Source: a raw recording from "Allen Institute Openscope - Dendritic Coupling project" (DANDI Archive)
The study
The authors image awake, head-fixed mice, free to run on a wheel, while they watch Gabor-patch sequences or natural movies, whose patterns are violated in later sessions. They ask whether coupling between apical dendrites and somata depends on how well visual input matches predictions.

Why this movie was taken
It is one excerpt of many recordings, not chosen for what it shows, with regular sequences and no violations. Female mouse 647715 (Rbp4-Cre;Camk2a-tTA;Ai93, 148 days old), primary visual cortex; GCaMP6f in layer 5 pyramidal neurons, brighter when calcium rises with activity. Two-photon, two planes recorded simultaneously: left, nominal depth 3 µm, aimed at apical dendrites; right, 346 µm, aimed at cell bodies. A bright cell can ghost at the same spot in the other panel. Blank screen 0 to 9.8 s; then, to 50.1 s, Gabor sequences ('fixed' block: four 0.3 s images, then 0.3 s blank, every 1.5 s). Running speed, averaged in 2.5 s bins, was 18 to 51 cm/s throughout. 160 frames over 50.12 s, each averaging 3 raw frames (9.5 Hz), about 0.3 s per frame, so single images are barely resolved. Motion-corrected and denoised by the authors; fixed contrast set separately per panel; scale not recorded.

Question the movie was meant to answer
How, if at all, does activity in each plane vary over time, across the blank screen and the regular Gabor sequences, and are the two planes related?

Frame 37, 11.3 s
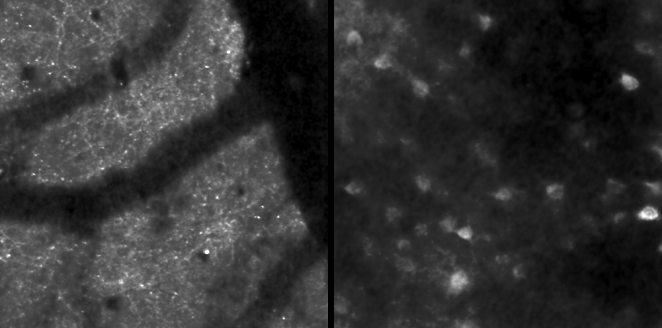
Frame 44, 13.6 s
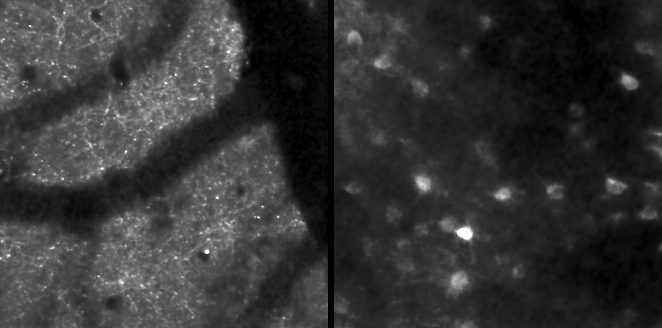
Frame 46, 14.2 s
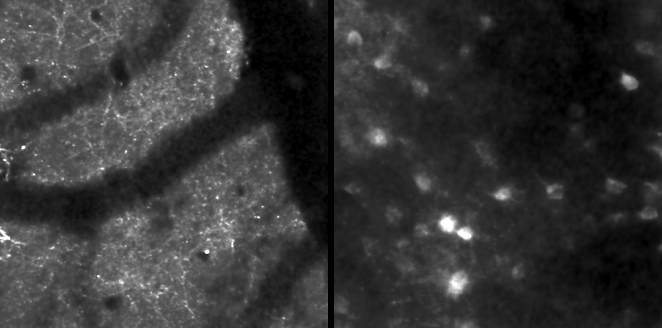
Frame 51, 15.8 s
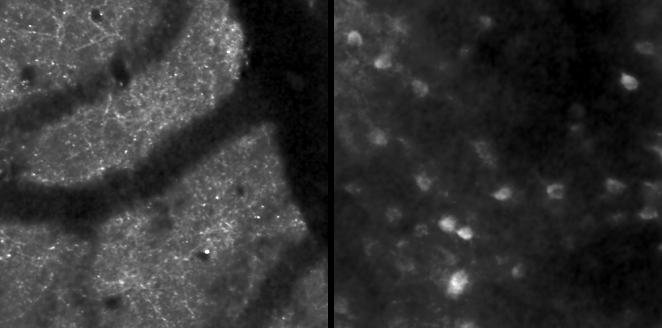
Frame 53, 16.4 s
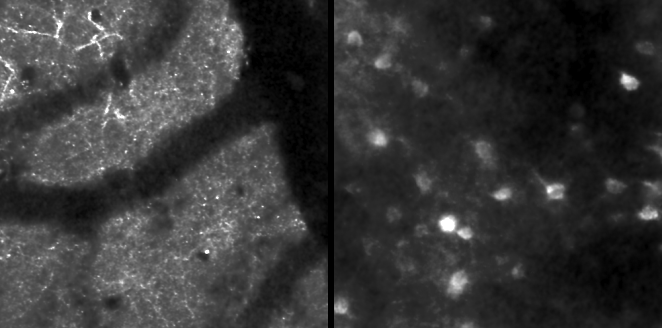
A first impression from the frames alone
One soma and one small dendrite cluster light together five times. Seen: the tapered soma bursts at about 10.4, 18.9, 29.3, 40.0 and 46.0 s, and each time short segments of the same middle-island set brighten within about one 0.3 s step and fade with it. They lie far from the soma's own position, so a ghost is unlikely. Known: back-propagating spikes or dendritic calcium spikes can link soma and tuft. Inferred: this is the best candidate soma-tuft pair in the clip, although a second neuron sharing its input would look the same. Only a few segments light, so either little of this tuft is in the plane or invasion is limited to some branches.

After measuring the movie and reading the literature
One neuron and its surface branches fire together
In a running mouse, all six calcium bursts of one deep cell body came with flashes in the same few surface dendrite pieces, and two of those pieces flashed with a cell at the matching place once more four days later, so they probably belong to that cell, although no connecting branch was traced.

Layer 5 pyramidal neurons send a trunk to the brain surface, where it spreads into a tuft. This movie records surface dendrites and cell bodies together. The first reader matched one edge soma with a few surface segments in five bursts. No trunk could be traced, so whether they are one cell is an inference throughout.

The match is real. The soma bursts six times, not five; frame 54 was missed and counts less, because neighbouring cells and dendrites fire then. The segments light at 6 of 6 bursts and never together without the soma: 9.6-14.6 noise units against at most 2.2 elsewhere. Circular shifts give at most 27 matching island pixels against 126, held-out events are recovered, and this soma matches far better (r=0.76) than any other in view (0.33). The spots are not ghosts, and lateral movement is negligible. Averaging and denoising blur timing but would not make distant places coincide.

Four days later, with the mouse nearly still, a soma at about the registered place brightens once, and the two main surface blobs lie where segments A and C should be. Almost nothing else is active. Cells merely sharing a busy network would not be expected to do this. It is one event, however; registration is moderate and failed when restricted to the deep edge, and C alone flared weakly once without the soma. The second same-mouse movie was too crowded to tell. I put common ownership at about 0.80.

Direction and mechanism are untested. Segments mostly rise slightly before the soma, which faster dendritic signals and 0.3 s averaging can explain. Six onsets show no locking to the visual cycle.

This is ordinary biology. In traced V1 layer 5 neurons, 98.6% of tuft events are paired with the soma (PMC6974354). The dataset was made to study this coupling; I found no paper from it, and its record reports no result.

One less ordinary feature remains, on five bursts of one cell. Segments do not scale together: B1 is absent at burst 61 while C and D are strong; A is strong at 34 and 128 but weak at 61 and 94. This survives leaving out clipped pixels and allowing 20-30% error. Variable invasion of tuft branches is reported (PMC13050696). Mixed ownership, micron-scale focus changes or denoising could produce the same, so I give branch re-weighting 0.22. The full session at native rate, with a z-stack, would decide.

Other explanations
1. A second neuron with shared input (about 0.13): same coincidence without identity. Against: somata (79,293) and (215,311), which join several bursts, also fire without the cluster, and the pair fires nearly alone on another day. An always co-firing cell outside the field cannot be excluded.
2. Segments from more than one neuron, one of them this cell (about 0.2, overlapping with 1): explains the changing branch ratios and C's lone flare.
3. Crosstalk (<0.01): positions over 100 px from the soma's; right panel does not follow it there.
4. Motion or focus: <0.03 for the events, about 0.25 as a cause of the changing ratios. Local texture at events correlates 0.86-0.93 with the median, except at frame 54; a plane from another day, nominally 3 um away, gives 0.5. That control mixes depth with four days' change, so shifts of a micron or so are not excluded.
5. Chance (<0.01): shifts, held-out events, another-day repeat.
6. Projection, averaging, excerpting: averaging 3 raw frames and denoising blur timing and can alter amplitudes, but would not make distant parts of two planes coincide. The 50 s excerpt was not chosen for this; the pair was, by the reader.

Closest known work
Nearest, opened: PMC6974354 (Francioni 2019; passages). V1 layer 5, awake mice, soma, trunk and tuft. Same: tuft events are widespread and 98.6% have a somatic partner. Differs: sparse labelling and traced neurons; sibling branches r=0.92, 3% branch-specific events, about 40% of somatic events not seen in the tuft. Here: untraced, denser labelling, 6/6 bursts with tuft signal, A-D segment correlations 0.74-0.89 (event 54 excluded). Left as new: only a further, untraced example, and possibly the changing branch ratios. Beaulieu-Laroche 2019, as described inside it: high trunk-soma coupling; not opened.
PMC13050696 (passages opened): review; back-propagating spikes fail in some tuft branches on some trials (37% of neurons in Short 2017, somatic current injection).
PMC10860604 (passages opened): somata and tufts in separate recordings.
PMC13537764, PMC10192216: abstracts only, not opened.

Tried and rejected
Stimulus locking (Rayleigh p about 0.36). Crosstalk. Focus shift: local texture does not separate strong from weak events; imperfect control in a check. Clipping as the cause of changing ratios. rec_15984640 for the same pair: too crowded. Deep-edge registration to rec_15984544 failed. A first lag and right-panel test returned NaN, redone in a check. In a check the B1 value is meaningless (blob was background) and D was a 4-pixel blob.

